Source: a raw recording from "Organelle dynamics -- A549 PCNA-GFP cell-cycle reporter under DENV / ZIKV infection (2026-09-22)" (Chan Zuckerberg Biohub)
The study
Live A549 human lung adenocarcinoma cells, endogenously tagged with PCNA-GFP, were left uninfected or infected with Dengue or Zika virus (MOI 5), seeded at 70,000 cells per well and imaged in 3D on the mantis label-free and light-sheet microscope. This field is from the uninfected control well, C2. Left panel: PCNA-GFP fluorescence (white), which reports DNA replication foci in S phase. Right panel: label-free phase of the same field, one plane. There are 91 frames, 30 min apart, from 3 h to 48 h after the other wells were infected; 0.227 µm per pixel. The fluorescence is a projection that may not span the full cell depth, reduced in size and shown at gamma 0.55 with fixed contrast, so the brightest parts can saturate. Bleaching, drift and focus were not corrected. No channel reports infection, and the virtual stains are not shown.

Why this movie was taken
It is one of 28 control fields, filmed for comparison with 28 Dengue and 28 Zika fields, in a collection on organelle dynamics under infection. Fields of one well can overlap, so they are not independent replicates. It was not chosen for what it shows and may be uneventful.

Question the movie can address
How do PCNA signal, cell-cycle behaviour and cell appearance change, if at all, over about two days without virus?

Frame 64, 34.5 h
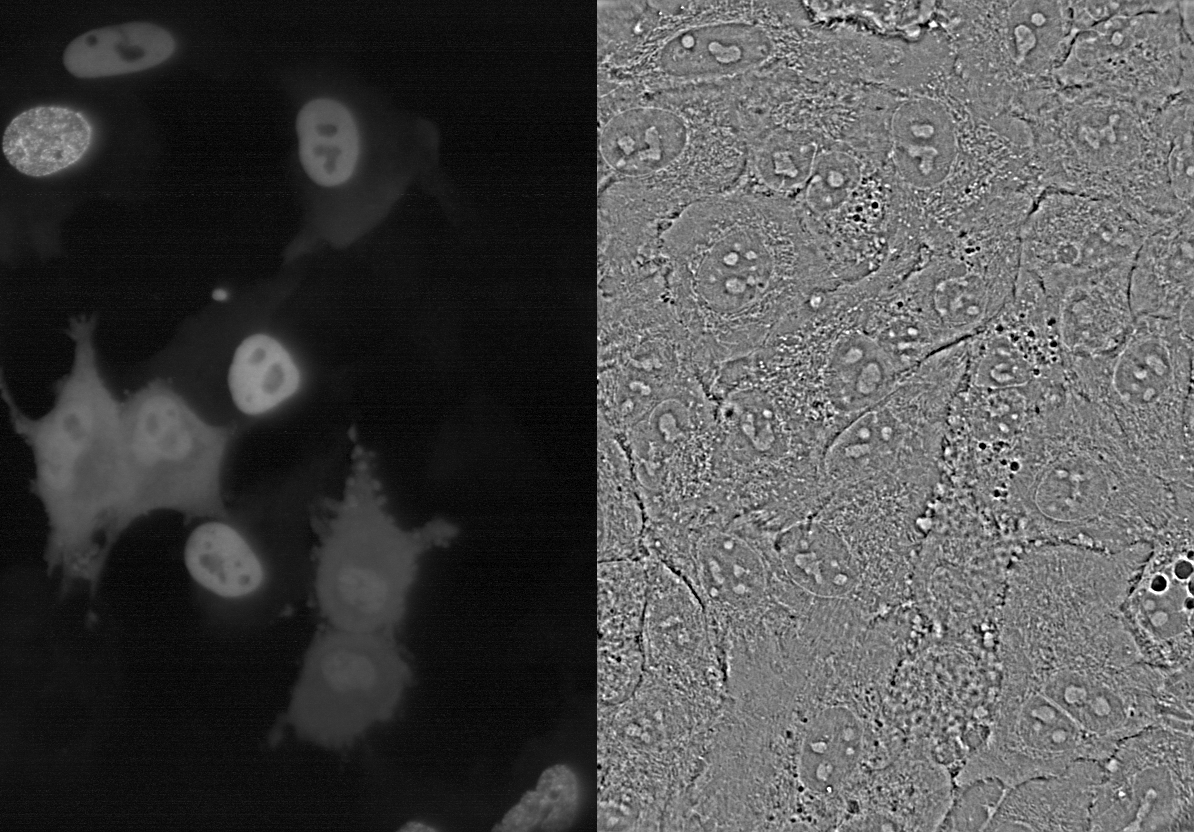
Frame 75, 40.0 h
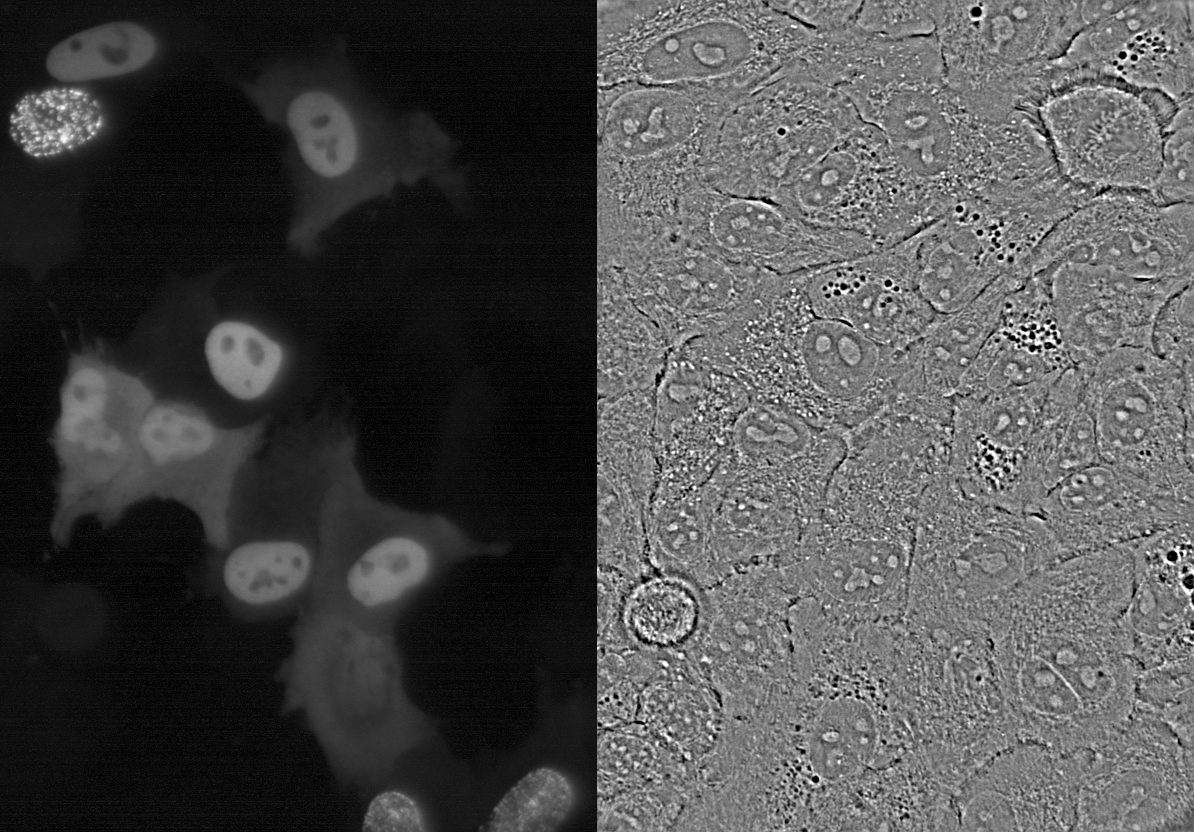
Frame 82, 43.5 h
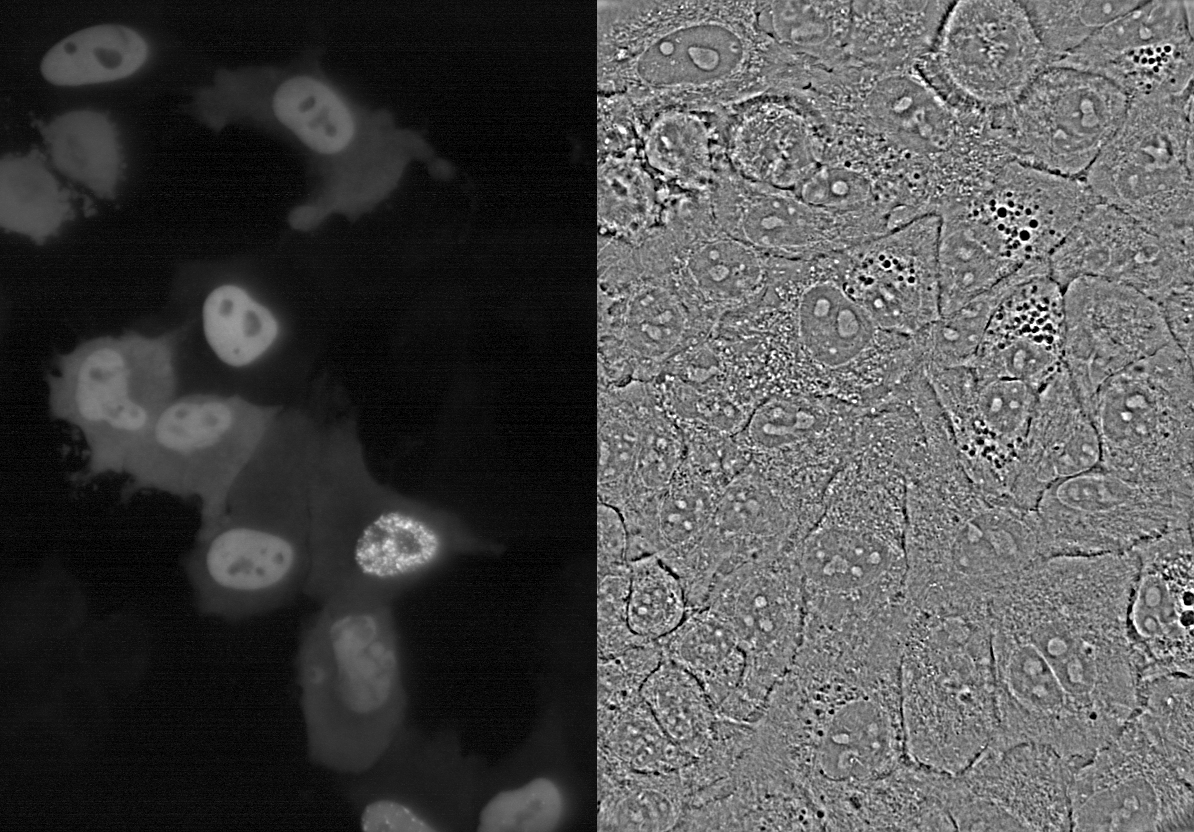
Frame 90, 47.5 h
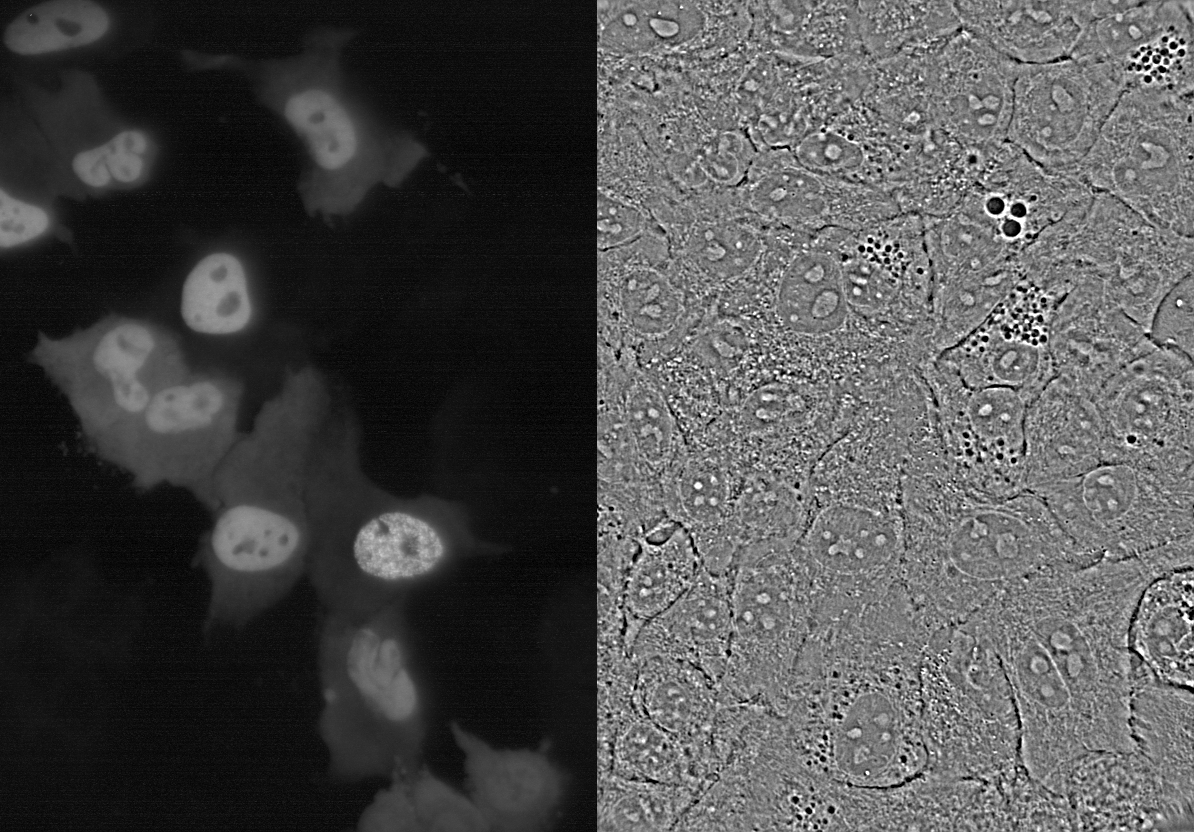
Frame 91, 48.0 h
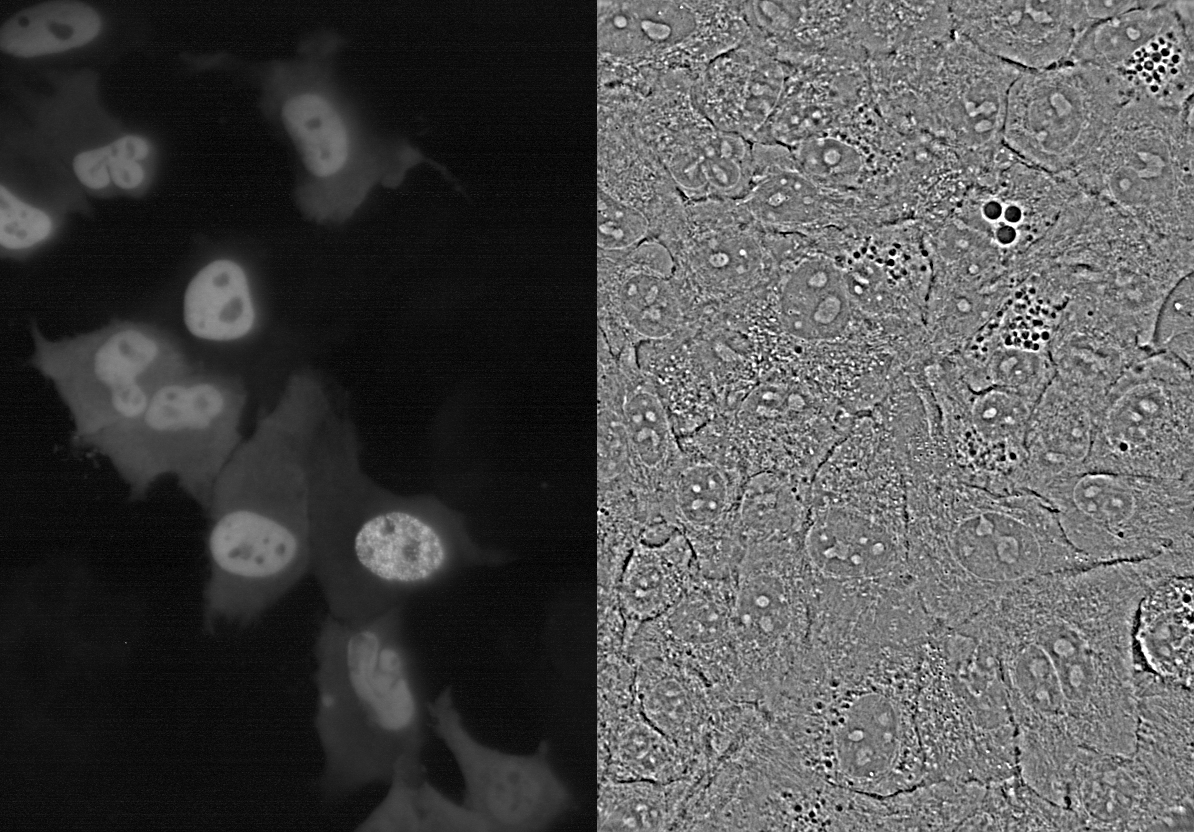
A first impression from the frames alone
A folded interphase nucleus loses its PCNA within 30 min and refills about 3 h later. Seen: the nucleus had imported PCNA to well above its cytoplasm, then fell to nearly cytoplasmic level by 39.5 h while the cytoplasm brightened and the cell stayed flat. PCNA is nuclear again at 42.0 to 42.5 h, and a small PCNA-positive body then lies beside the nucleus. Established: interphase envelopes can rupture and be resealed by ESCRT-III, and misshapen nuclei are more prone to it. Inference: rupture and slow repair, with a possible micronucleus. It happens in an uninfected cell inside a confluent sheet without obvious squeezing, and its parent carried nuclear buds.

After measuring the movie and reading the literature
Folded cancer nucleus leaks, then slowly refills
In one uninfected lung cancer cell, a folded nucleus about five hours after division lost about half of its PCNA signal to the rest of the cell within 30 minutes, kept losing it slowly for another hour, and regained it about five hours after the loss began, which most likely means its envelope broke and was repaired.

This is one event in one nucleus. The lower daughter of a formerly budded cell divides at about 34 h, rebuilds a grooved nucleus and imports PCNA in step with its sister. Between 39.0 and 39.5 h the brightest part of the nucleus loses 48% of its signal, and by 40.5 h it has lost 60% (fixed-row profile). Cytoplasm rises by half, then by 80%. Region averages show a steeper fall, partly because the nuclear outline had to be set by hand while contrast was low. Summed cell signal does not fall (881, 935, 931), though scaled to the brightening sister it drops by about 10% by 40.5 h. Most of the protein therefore moved out of the nucleus and stayed in the cell. The cell does not round up, and the grooves can be followed in place throughout.

Refilling is under way at 41.5-42.0 h, half-complete at about 42.5 h and complete by about 44.0-44.5 h. Once under way it was about as fast as after mitosis, so the long recovery reflects a barrier open for about an hour or more rather than slow import. That is an inference.

Envelope rupture with delayed repair is the best reading, about 85%. No second reporter or DNA label exists here, so the break is not seen, and a transport fault remains possible. The archive's projection may miss depth, and 30-min sampling hides the start. Moving out of the projected depth alone should not raise the cytoplasm while keeping the folds visible, but only full-depth data could settle it. Folding as the cause is untested; other lobed nuclei in this and another control field did not show such a loss. The ring-shaped body beside the nucleus may be a fragment or a vesicle.

No second case was found in 5 other movies: 0 of 3 control, 0 of 1 Dengue, 0 of 1 Zika, or 1 event in about 1,605 control nucleus-hours. The detector was validated on this event only. No rate and no comparison with infection follows.

The record has no paper. The nearest paper opened, PMC4962089, reports the same loss and recovery in lamin-deficient and, rarely, lamin-normal cells, with slow-class half-times of 67±43 min. Bleb formation within 12 h of mitosis (PMC13761373) and lamin-B1 thinning at curved A549 nuclear sites (PMC8928808) are also known. The leaky daughter shows no S-phase foci by 48 h while its sister starts at 43.0 h, but the non-leaking left pair shows none either for over 16 h. This is a clear example of a known process.

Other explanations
1) Transport fault or active export without a break: about 6%; the speed argues against it, but PCNA alone cannot exclude it. 2) Aborted or partial mitotic envelope breakdown: about 4%; no rounding, division only 5 h earlier, no S-phase foci seen between, one nucleus refills in place. 3) Nucleus leaving the projected depth: about 3%; against it are the rising cytoplasm, the near-constant sum and visible folds, but full depth is not available. 4) Dying cell: about 1%; nuclear PCNA recovers and the cell persists to 48 h. 5) Bleaching or degradation: <1%; cytoplasm rises and the sister brightens. For the side body only: a vesicle or phagosome, about 50%; droplets move in this cell.

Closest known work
Nearest opened: PMC4962089 (Robijns 2016, passages read): spontaneous ruptures in lamin A/C-deficient MEFs and, at low frequency, in lamin-normal human HT-WT cells; recovery half-time 54±44 min, slow class 67±43 min; rupture-prone nuclei more deformed. Same: loss and recovery of a nuclear reporter. Different: cell line, small NLS reporter, shorter average recovery (here half-recovery about 3 h after the loss, sampled every 30 min with the larger PCNA-GFP). PMC13761373 (passages read): blebs form within 12 h after mitosis, mostly before ruptures, in MEFs. PMC8928808 (passages read): A549 lamin-B1 dilutes at curved nuclear sites; rupture studied under aspiration or pores. PMC10329659 (passages read): A549 squeezed through Transwells; cell cycle and repair. PMC11123513 (review, passages read): spontaneous rupture and curvature. PMC3342953 (Vargas 2012, 'Transient nuclear envelope rupturing during interphase in human cancer cells'): not available, known by title only, probably the closest precedent. PMC12669966, PMC7529418: abstracts only. Left as new: only the instance, endogenous PCNA as reporter in an unperturbed A549 cell.

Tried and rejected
Global artefact: rejected by background, saturation and the sister's course. Mitosis: rejected. My first wording that re-import was slower than after mitosis is withdrawn: the matched part of the two curves is about equal, and masks differ. My first wording that total signal was conserved is narrowed to within about 10%. Summed signal after 43 h was not used because the mask spills into a neighbour; frame 64 of the upper daughter in a check was mis-segmented and not used. The one-frame speck at 41.5 h was not interpreted. Left pair with bright cytoplasm for about 17 h: gradual filling, no sudden loss, not counted.

